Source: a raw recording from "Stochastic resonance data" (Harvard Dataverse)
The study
The authors combine perforated-patch current clamp with calcium imaging of isolated rabbit sinoatrial node (heart pacemaker) cells, injecting sine waves or noise of different amplitudes, to examine the role of stochastic resonance.

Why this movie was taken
It is one of forty recordings; some may be repeat trials on one cell. No stimulus is given for 0-10 s (frames 1-250, its own baseline); white-noise current, listed amplitude 25 pA, is injected through the pipette for 10-20 s (frames 251-500). No drug is listed. Top: calcium indicator fluorescence (dye not recorded), grey, fixed contrast. Bottom: same field as smoothed dF/F, black 0 to white 0.55, relative to each pixel's slowly varying 25th percentile, so slow or sustained changes may be muted; movement or focus shifts also show. Each 40 ms frame averages 16 camera frames (400 per second, inferred), binned 2x2, so faster events are blurred. Pixel size is unknown, voltage is not shown, and nothing in view is labelled; other cells or debris may be present. Straight horizontal steps or fine grids are probably camera artefacts. Brightness is not comparable between movies.

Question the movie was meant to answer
What does the calcium signal do without stimulus and during injected noise, and does it differ between the two periods?

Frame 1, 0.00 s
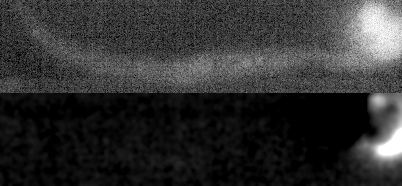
The long, thin, curved body crossing the field is most likely the sinoatrial node cell, a spindle-shaped pacemaker, though nothing is labelled. In such cells, as known from other work, the sarcoplasmic reticulum releases calcium locally through ryanodine receptors during diastole. Sodium-calcium exchange turns that release into inward current, which, with the funny current and calcium channels, carries the membrane to threshold. The action potential then opens L-type channels and triggers a cell-wide calcium transient, and SERCA refills the store. The experiment will ask whether small random current through the pipette can change this behaviour, perhaps by helping a weak or silent oscillator reach threshold.

Now, before any injection, the spindle cell is at low calcium: its indicator signal is dim, and dF/F along its length is near zero, with no transient and no distinct local release. One frame cannot say whether it is dormant or between beats. The very bright rounded body at one end may be a second cell, a rounded, calcium-loaded cell or debris. Its strong dF/F hugs one edge as a crescent, with a sharply cut-off dark area on the opposite side, which suggests displacement or a focus shift more than calcium release.

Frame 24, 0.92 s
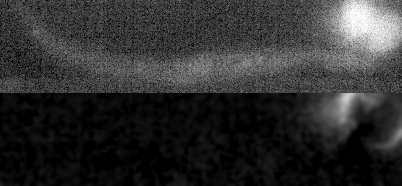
The spindle cell stays quiet through nearly the first second of baseline: no cell-wide calcium transient appears along its length, and its shape holds still, with no sign of contraction. Isolated rabbit pacemaker cells that beat steadily near body temperature usually fire two or three times a second, so this silence leans toward a dormant or very slow cell, though a longer pause is still possible. At about 0.5 s, two faint, separate patches lie on the cell body and are gone at the next look. They could be small local releases through ryanodine receptors, too weak or scattered to bring the membrane to threshold, but they barely exceed the background flicker.

The bright rounded body is drifting away from its starting place. Its trailing-edge dF/F crescent fades while a new bright band grows at its advancing edge, which strengthens the displacement reading over calcium release. The drift probably reflects a loosely attached cell or debris carried by the bath.

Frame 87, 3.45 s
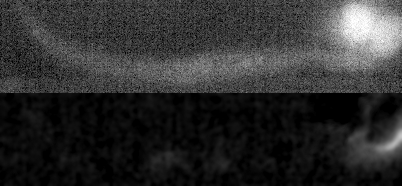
The spindle cell fires no beat in this stretch, but at about 1.16 s it shows a faint calcium rise along nearly its whole length, lasting only about 0.1 s. Mean dF/F reaches about 0.03 and the raw indicator signal brightens by about 5%, more than the surrounding background does. Several weak ryanodine-receptor releases overlapping for a moment would explain it. There is no twitch, and the steady two-to-three-per-second rhythm of a beating pacemaker cell is absent.

Faint, blurred patches also appear on the middle of the cell body, one at about 2.2 s and two together now, each brief and only slightly above the flicker. They modestly strengthen the reading of weak local release. In dormant pacemaker cells, other work finds that such releases persist but are small and disorganised (in guinea pig, PMC8063038); that may apply here.

The bright rounded body, apparently two touching lobes, moves back the way it came, with its dF/F band switching sides. My earlier "drift" is better described as rocking, probably from bath flow or vibration, although contraction in that body cannot be excluded.

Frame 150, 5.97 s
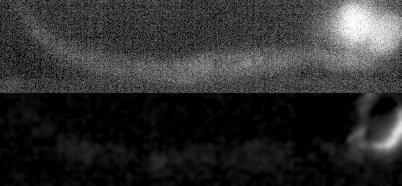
The spindle cell still fires no beat, but weak release continues and once more spreads briefly along the cell. A compact patch partway toward the thin far end at about 3.73 s, accompanied by a fainter one on the middle, and another on the middle at about 4.3 s fit local ryanodine-receptor release; both main patches stand well above the flicker and last under about 0.1 s.

From 5.89 s scattered patches appear on the cell, and now a faint dF/F elevation, about 0.02, traces much of its length while the surrounding background stays dark, much as at 1.16 s. Several local releases overlapping is the likeliest cause: the rise begins as separate patches and has no preceding transient, so it is not the tail of a beat. It could still be an onset, but no twitch accompanies it and the raw indicator signal brightens by only about 3%.

The bright two-lobed body keeps rocking, its edge bands strengthening and fading. It passed through a similar position shortly before 5 s, when the spindle cell was dark, so that movement alone poorly explains the new signal, though a small focus shift remains possible.

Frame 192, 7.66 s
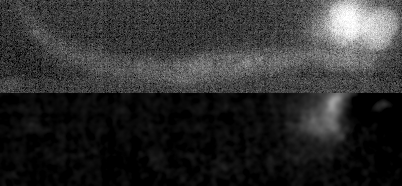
The spindle cell falls back to quiet: the faint rise along its length at 5.97 s does not build, and the elevation is gone by about 6.05 s, having lasted roughly 0.15 s from its first patches. A cell-wide action-potential transient should be larger and longer, so several local ryanodine-receptor releases that briefly overlapped are the better explanation. No beat follows in the rest of this interval, and the cell is not pacing.

Only faint patches follow, on the middle of the cell at about 6.9 and 7.3 s, barely above the flicker. They may be further local releases, but a slight edge shift could look similar. The cell shows no twitch.

The two-lobed body swings back toward the spindle's middle, and its dF/F band switches to the leading side while the spindle stays dark, so this movement is not driving calcium signals there.

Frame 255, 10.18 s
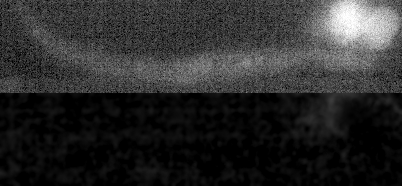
The spindle cell finishes its unstimulated baseline without a beat, but twice more its calcium rises faintly along the cell. At 8.54-8.62 s patches on the middle spread into a brief elevation of about 0.03 dF/F that traces most of the cell, and at about 9.14-9.30 s a weaker one does the same. Each is over in 0.1-0.2 s and causes no twitch. They resemble the rise at 5.97 s and fit several local ryanodine-receptor releases overlapping, too weak to bring the membrane to threshold. With no strong transient at any moment of the 10 s baseline, this cell behaves as dormant here, yet its store is still releasing.

The current now entering through the pipette should jostle the membrane voltage in both directions. If the cell rests close to threshold, chance depolarisations could open enough L-type channels to trigger a transient. The first 0.18 s has produced none, but that is too short to judge.

The two-lobed body is nearly still at 8.58 s, so its movement does not explain that rise. It rocks away by 9.3-9.5 s and back by 10.18 s. That rocking began before the noise, so it is not a response to it.

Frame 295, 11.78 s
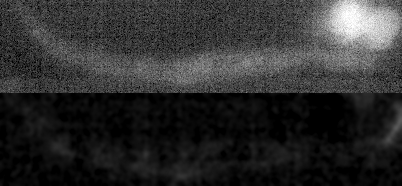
About 1.8 s into the noise, the spindle cell shows another faint calcium rise along much of its length, the second since the injection began. Two weak patches lie well apart at 10.70 s. At 11.26-11.34 s a brief elevation outlines much of the cell, strongest in its middle, at roughly 0.04 dF/F; the background brightens a little too, so part of it is not cellular. It is gone within about 0.1 s. A small patch toward the far end follows at 11.50 s, and by 11.78 s dF/F faintly traces the cell from the far end through the middle.

Noise-driven depolarisation could have opened some L-type channels, or several local ryanodine-receptor releases may have overlapped. The cell shows no twitch, and because similar brief rises occurred several times without stimulus, these cannot be credited to the noise.

The two-lobed body has swung away, lighting its outer edge. That edge was already bright at 11.50 s while most of the spindle was dark, so shared motion is a weaker explanation, but a focus shift is not excluded.

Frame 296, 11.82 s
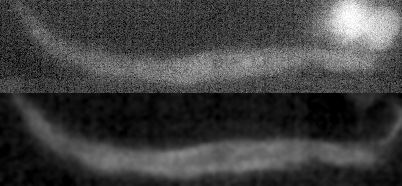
The spindle cell fires: within one 40 ms frame, calcium rises along its whole visible length, with dF/F jumping from near background to roughly 0.15-0.2 and the raw indicator signal brightening too. A calcium wave, which in cardiac cells typically travels about 100 µm per second (PMC8706945), would cover only a few micrometres in that time. The near-simultaneous rise therefore points to an action potential opening L-type channels everywhere at once, probably with ryanodine-receptor release adding to the entry. The two-lobed body barely changes, so neither movement nor a lighting change explains it.

The faint rise at 11.78 s now looks more like the foot of this transient than a separate weak event: late diastolic release, or the first milliseconds of the upstroke caught in that frame. No twitch is visible yet, though contraction normally lags calcium.

The cell is excitable, and nothing comparable occurred at any moment of the baseline. Noise may have carried it to threshold, but one beat cannot exclude a chance spontaneous one.

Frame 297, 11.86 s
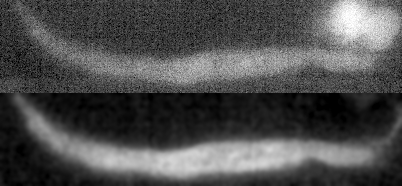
The spindle cell's transient is still climbing: dF/F nearly doubles in 40 ms along the whole visible length, to roughly 0.35-0.4 in the middle and 0.25-0.3 toward both ends, and the raw indicator signal brightens with it. The cell rises nearly everywhere together, with no moving front, which strengthens the action-potential reading over a wave. Calcium entry through L-type channels, amplified by ryanodine-receptor release, is probably still outpacing removal by SERCA and sodium-calcium exchange; the indicator's own binding may also lag. Slightly brighter patches in the middle might mark stronger release sites, but could be noise. The outline barely moves, so no twitch is evident yet.

This steep rise is about ten times larger than any of the brief, faint elevations seen before it, which makes those unlikely to have been beats.

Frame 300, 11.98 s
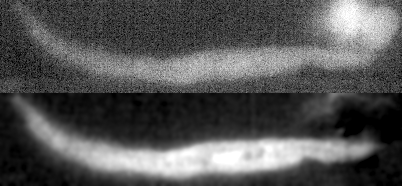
The spindle cell's transient slows toward its peak: after the steep upstroke, calcium gains only about a quarter more over 120 ms, suggesting that L-type entry and ryanodine-receptor release are coming into balance with SERCA and sodium-calcium exchange, though indicator lag may prolong the climb. Middle and ends gain by similar proportions, but the middle starts higher and reaches the 0.55 display limit in places. Two small dimmer spots persist there from 11.90 s, perhaps organelles or other structures with a smaller dF/F.

The cell now twitches. From about 11.94 s its end beside the two-lobed body shifts sideways and tapers, its lower edge lifting, roughly 0.1 s after the upstroke, as expected if calcium binding to troponin drives contraction. The two-lobed body is jerked the same way, sideways off the cell and slightly toward the spindle's middle, far faster than its sideways drift over the preceding seconds. The contracting spindle probably pulls it, unlike its slower rocking without transients, though coincidence cannot be excluded from one beat.

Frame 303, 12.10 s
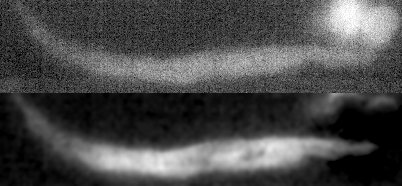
The spindle cell passes its calcium peak at about 12.02 s and begins to relax, so removal now outpaces supply. L-type entry and ryanodine-receptor release are probably shutting down as the membrane repolarises, while SERCA refills the store and sodium-calcium exchange expels calcium.

The decline is uneven. By 12.10 s the thin far end has lost roughly half its dF/F, while the thicker middle has lost only about a fifth, and the raw indicator signal dims along with it. A slender process has more membrane per volume, so exchange could clear it faster; less store release there is another possibility. The even rise followed by uneven decay still fits an action-potential transient.

The end beside the two-lobed body keeps narrowing, with darkness spreading along its lower edge as the two-lobed body shifts slightly away. Continuing contraction is likely, but displacement mixes with calcium decline there, so I would not read that end's dimming as clearance alone.

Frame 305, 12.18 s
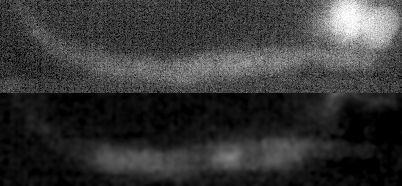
The spindle cell clears most of its transient in 80 ms. dF/F along the thicker middle falls from just under 0.4 to about 0.12, the thin far end is almost back to baseline, and the raw indicator signal dims too. Such a steep fall suggests calcium entry and release have largely ended while SERCA and sodium-calcium exchange work strongly.

Decay is patchy: dimmer stretches separate brighter ones, and one compact spot in the middle, already distinct at 12.14 s, outlasts its surroundings at about 0.2. It may be a slow-clearing compartment such as the nucleus, or late ryanodine-receptor release. The end beside the two-lobed body loses its pointed signal and its lower edge seems less indented, while the two-lobed body springs most of the way back from its sideways jerk, which fits early relaxation.

From upstroke to near clearance this beat has kept calcium strongly raised for more than 0.3 s along the whole cell. The earlier faint elevations lasted 0.1-0.2 s and were about a tenth as large, so they were not beats but probably overlapping local releases.

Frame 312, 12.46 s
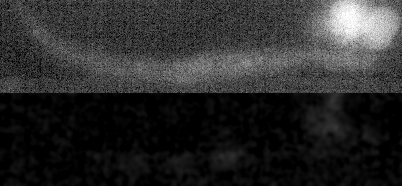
The spindle cell finishes clearing its transient and returns to rest: by 12.34 s dF/F along most of its length is near background, about half a second after the upstroke. SERCA and sodium-calcium exchange have probably removed most of the released calcium. No second transient follows by 12.46 s, so the beat has not started a rapid rhythm.

The compact middle spot fades steadily in one place, from about 0.2 at 12.18 s to a trace of 0.05. That smooth decay favours a slow-clearing compartment, perhaps the nucleus, whose calcium rises a little later and decays much more slowly than the cytosol's in other cardiac cells (PMC10705675); renewed ryanodine-receptor release would more likely flare. The dark lower edge at the end beside the two-lobed body disappears, and that body has settled, consistent with relaxation.

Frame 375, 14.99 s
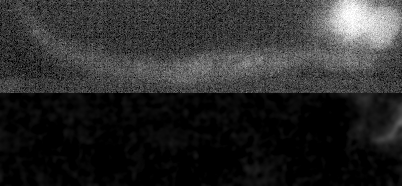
The spindle cell fires no further beat up to 14.99 s although noise is still being injected, so the noise is not driving regular pacing; at most it lifts the membrane to threshold occasionally. The cell is far from silent, however: local releases now stand out more clearly than in most of the baseline.

At about 12.75 s, 0.9 s after the upstroke, a distinct patch of roughly 0.1 dF/F lights the thin far end. At 12.91-12.95 s three patches appear, one near the far tip and two in the middle. At about 13.1-13.2 s the strongest one flares for roughly 0.15 s at the end beside the two-lobed body, with a weaker one partway toward the far end. Weaker patches recur at the far end at 13.55, 14.07 and 14.75 s. All fade in place without recruiting the whole cell. They fit ryanodine-receptor release from a refilled store, perhaps better loaded after the beat, yet still too local to reach threshold.

One middle patch at 12.95 s flares at the slow-clearing spot after that spot had gone dark, so release can occur at or over that site even if the spot itself is a nucleus.

The two-lobed body drifts slowly outward by 14.59 s without any matching signal in the spindle, so it can move without the spindle contracting.

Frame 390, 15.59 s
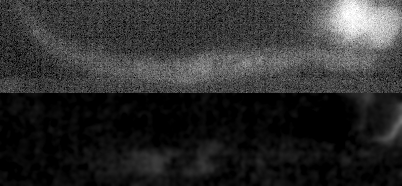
The spindle cell now raises calcium over a broad stretch of its middle, after about half a second of scattered, weak activity. Small patches come first: one partway toward the thin far end at 15.07 s, one on the middle nearer the two-lobed body at 15.39 s, and a fainter one between those positions at 15.47 s. Each is gone by the next look, consistent with brief local ryanodine-receptor releases, though barely above the flicker.

By 15.59 s two much broader patches flank the last site, with a fainter elevation extending toward both ends and a slight brightening of the raw indicator signal. This could be several releases overlapping, which sodium-calcium exchange would turn into depolarising current, or the foot of a second action-potential transient, as at 11.78 s. It is patchier than that foot, so I cannot yet call it a beat. No twitch is visible, and the two-lobed body shifts only slightly, making motion an unlikely cause.

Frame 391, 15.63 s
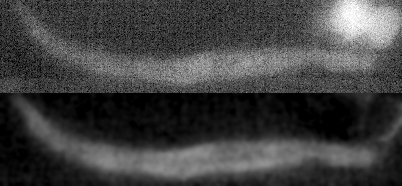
The spindle cell fires a second strong beat during the noise, 3.8 s after the first. Within one 40 ms frame dF/F climbs to about 0.2 along the whole visible length, including both ends that were near background at 15.59 s, and the raw indicator signal brightens with it. So fast and even a rise again fits an action potential opening L-type channels everywhere, with ryanodine-receptor release probably adding to it, rather than a wave spreading from the earlier patches.

That settles the doubt at 15.59 s: the broad middle patches preceded a beat. Their unevenness, now swamped by the uniform rise, favours late diastolic local release over the upstroke's first milliseconds. Such release could have helped noise carry the membrane to threshold through sodium-calcium exchange, but without voltage their shares cannot be separated.

No twitch is evident yet, and the two-lobed body continues a slow swing toward the spindle's middle that began before the beat. Two strong beats in 5.6 s of noise, against none in 10 s of baseline, suggests more frequent firing, but the numbers are small.

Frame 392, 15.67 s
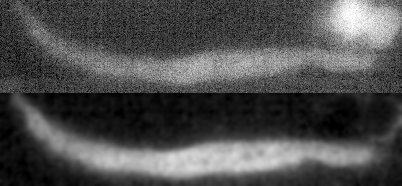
The spindle cell's second transient keeps climbing along its whole length, so calcium entry through L-type channels and ryanodine-receptor release together probably still outpace removal, with indicator lag possibly adding to the climb. In 40 ms dF/F in the middle goes from about 0.2 to nearly 0.4, and toward the ends from about 0.17 to 0.28, with no front moving along the cell. This matches the level the first beat had reached at 11.86 s, a similar stage of its rise. That similarity fits an all-or-none action potential drawing on a store that SERCA had refilled over 3.8 s, rather than a response graded with the noise.

Two small dimmer spots in the middle, faint at 15.63 s, now stand out in the same places as their surroundings brighten. They are brighter than the cell around them at rest, so they are probably dye-rich structures whose fluorescence rises proportionally less, rather than a motion effect. No twitch is evident, and the two-lobed body hardly jerks, only continuing its slow swing.

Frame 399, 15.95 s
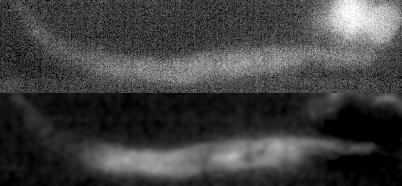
The spindle cell completes its second calcium rise and begins to relax. Calcium peaks at about 15.79-15.83 s, with the middle reaching the display limit in places, then falls quickly, so SERCA and sodium-calcium exchange now outpace L-type entry and ryanodine-receptor release. By 15.95 s the thin far end is nearly back to baseline while the middle keeps roughly 0.25. This repeats the first beat's early clearance there, pointing to a lasting regional difference in removal or release. A compact middle patch again outlasts its immediate surroundings, at the same place as after the first beat, so a local structure becomes more plausible than chance late release.

The cell twitches again: from 15.75-15.79 s the end beside the two-lobed body lifts and tapers, about 0.12-0.16 s after the upstroke, much as before. The two-lobed body's slow swing toward the spindle's middle began before this beat and is not caused by it, but at this moment the body is again jerked sideways off the cell, as in the first beat. That repeat makes pulling by the contracting cell likelier than coincidence. The dimming at that end therefore mixes displacement with calcium clearance.

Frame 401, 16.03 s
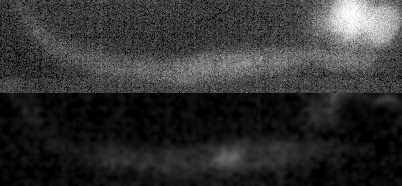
The spindle cell clears most of its second transient in 80 ms. dF/F along the middle falls from about 0.25 to roughly half that by 15.99 s and to about 0.06 by 16.03 s, while both ends are almost at baseline. Calcium entry and ryanodine-receptor release have probably largely ended, leaving SERCA and sodium-calcium exchange to dominate. This is about the level the first beat had reached at the same delay, 0.4 s after its upstroke, so the two beats share much the same time course, as expected if noise influences when the cell fires more than how it handles calcium.

The compact middle patch fades in place, more slowly than its neighbours, still near 0.16. A smooth repeat of the first beat's lag favours a slow-clearing structure, perhaps the nucleus, over fresh release.

The dark lower edge at the end beside the two-lobed body fills in by 16.03 s, the dark zone around that body shrinks, and the body springs back from its sideways jerk. This fits the cell relaxing and letting its neighbour return.

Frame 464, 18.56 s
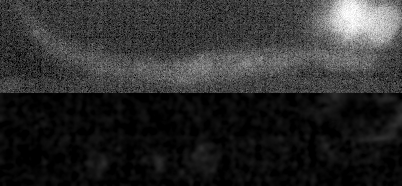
The spindle cell returns to rest after its second beat and fires no third, although noise is still being injected. By 16.43 s dF/F has fallen to background along nearly all of its length, including the slow-clearing patch. Nearly 3 s have passed since the last upstroke, so noise is still not producing regular pacing.

Local release nevertheless continues, some of it well above the flicker. A broad patch lights the thin far end at about 17.1 s. At 17.92-18.00 s a stronger episode starts as patches between the far end and the middle, peaks at about 0.1 dF/F in one compact site, and then appears farther along the middle, with a faint elevation around it. Neighbouring ryanodine-receptor clusters may be recruiting one another, yet the cell does not reach threshold. A compact patch follows at 18.12 s at the margin of the slow-clearing site, another at the far end at 18.40 s, and three barely visible ones now.

The two-lobed body swings toward the spindle's middle by about 16.9 s, then outward by 17.72 s, without any transient. Such slow swings are therefore independent of beating, unlike the brief sideways jerk that accompanied each beat.

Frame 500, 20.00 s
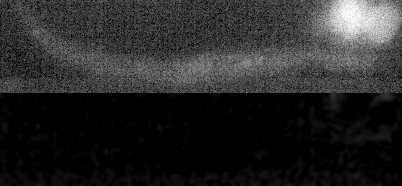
The spindle cell ends the recording without another beat in the last 4.4 s of noise, but it comes closer than most of this interval suggests. At 19.32-19.40 s two well-separated patches light up together, one toward the thin far end, at about 0.1 dF/F the clearest local signal of this stretch, and one in the middle, with a faint elevation joining them. They probably reflect near-synchronous ryanodine-receptor release that stays below threshold. Fainter patches follow at 19.76 s and are gone by 20.00 s, when the whole field's dF/F dips slightly and could hide weak signals. The two-lobed body swings slowly without a beat.

Overall, baseline calcium shows weak local activity and four brief, faint cell-wide rises but no beat, whereas noise brings two clear, similar beats 3.8 s apart, with stronger local releases more often, mostly after the first beat. A cell resting near threshold, occasionally tipped over by noise together with its own local release, would explain this. Chance remains possible: two random beats would both fall in the noise half one time in four. One noise amplitude without a recovery period cannot demonstrate stochastic resonance.

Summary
The spindle-shaped cell is probably a sinoatrial pacemaker cell. In such cells, as known from other work, local ryanodine-receptor release drives sodium-calcium exchange, whose inward current helps membrane channels reach threshold (PMC6121616). The action potential then opens L-type channels, triggering cell-wide calcium release that SERCA and exchange clear.

Without stimulus this cell fired no beat in 10 s. It showed weak local patches and four faint rises along much of its length (about 1.16, 5.95, 8.58 and 9.2 s), each lasting 0.1-0.2 s and about a tenth of a beat's size or less, probably overlapping local releases. During noise it fired strongly at about 11.8 s and 15.6 s. Each time calcium rose almost simultaneously along the cell, peaked within about 0.2 s and was largely cleared by about 0.5 s, with a twitch at one end. Between and after the beats, compact local releases continued, some stronger than in baseline. The neighbouring two-lobed body rocked slowly throughout, independently of the spindle, but was also jerked sideways for about 0.2 s with each beat, probably pulled by the contracting cell.

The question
Partly answered. Calcium without stimulus was near background (0.00-10.00 s), apart from local patches and brief faint rises. During noise the cell produced two strong, similar whole-cell transients (11.78-12.46 s and 15.59-16.43 s), separated and followed by intervals with only local release. The periods therefore differ, two clear beats against none, but noise did not establish regular pacing. Strong local patches were also commoner: 2 in 10 s of baseline against 17 in about 8 s of noise outside the beats, with none in the background. With a lower threshold the difference shrinks (32 against 44), and most followed the first beat, so a better-loaded store could contribute. Noise tipping a near-threshold cell is plausible. Cause is unproven: two chance beats would both fall in the noise half one time in four, voltage is hidden, and no recovery period follows. Another recording of what looks like the same cell (610) beats about twice a second before its noise begins, so quiescence here is a state rather than a fixed property. One amplitude cannot demonstrate stochastic resonance.

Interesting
First, the thin far end cleared calcium about 0.04 s before the thicker middle in both beats (12.10, 15.95 s). Its greater membrane per volume could speed exchange, or it may release less from its store, since its peak was also lower. The pattern is fairly certain, the cause is not. Compare regional decay with exchange or SERCA inhibited, and map both proteins.

Second, a compact middle patch outlasted its surroundings after both beats (12.18, 16.03 s) in the same place, and rose slightly later than they did. A similar patch lags in recording 610, so it is probably a fixed structure. A delayed, slowly decaying signal fits a nucleus (PMC10705675), though a flare there at 12.95 s shows that release can also occur at or over it. Confidence is high that the lag is real and moderate on its identity. A nuclear stain and confocal line scans would help.

Third, uneven calcium spread through the middle just before the second beat (15.59 s). Local release may have cooperated with noise to reach threshold. Confidence is low, since the first beat's foot (11.78 s) was less patchy, and similar broad release at 19.36 s led to no beat. Record voltage simultaneously, repeat identical noise many times, and test with ryanodine receptors blocked.

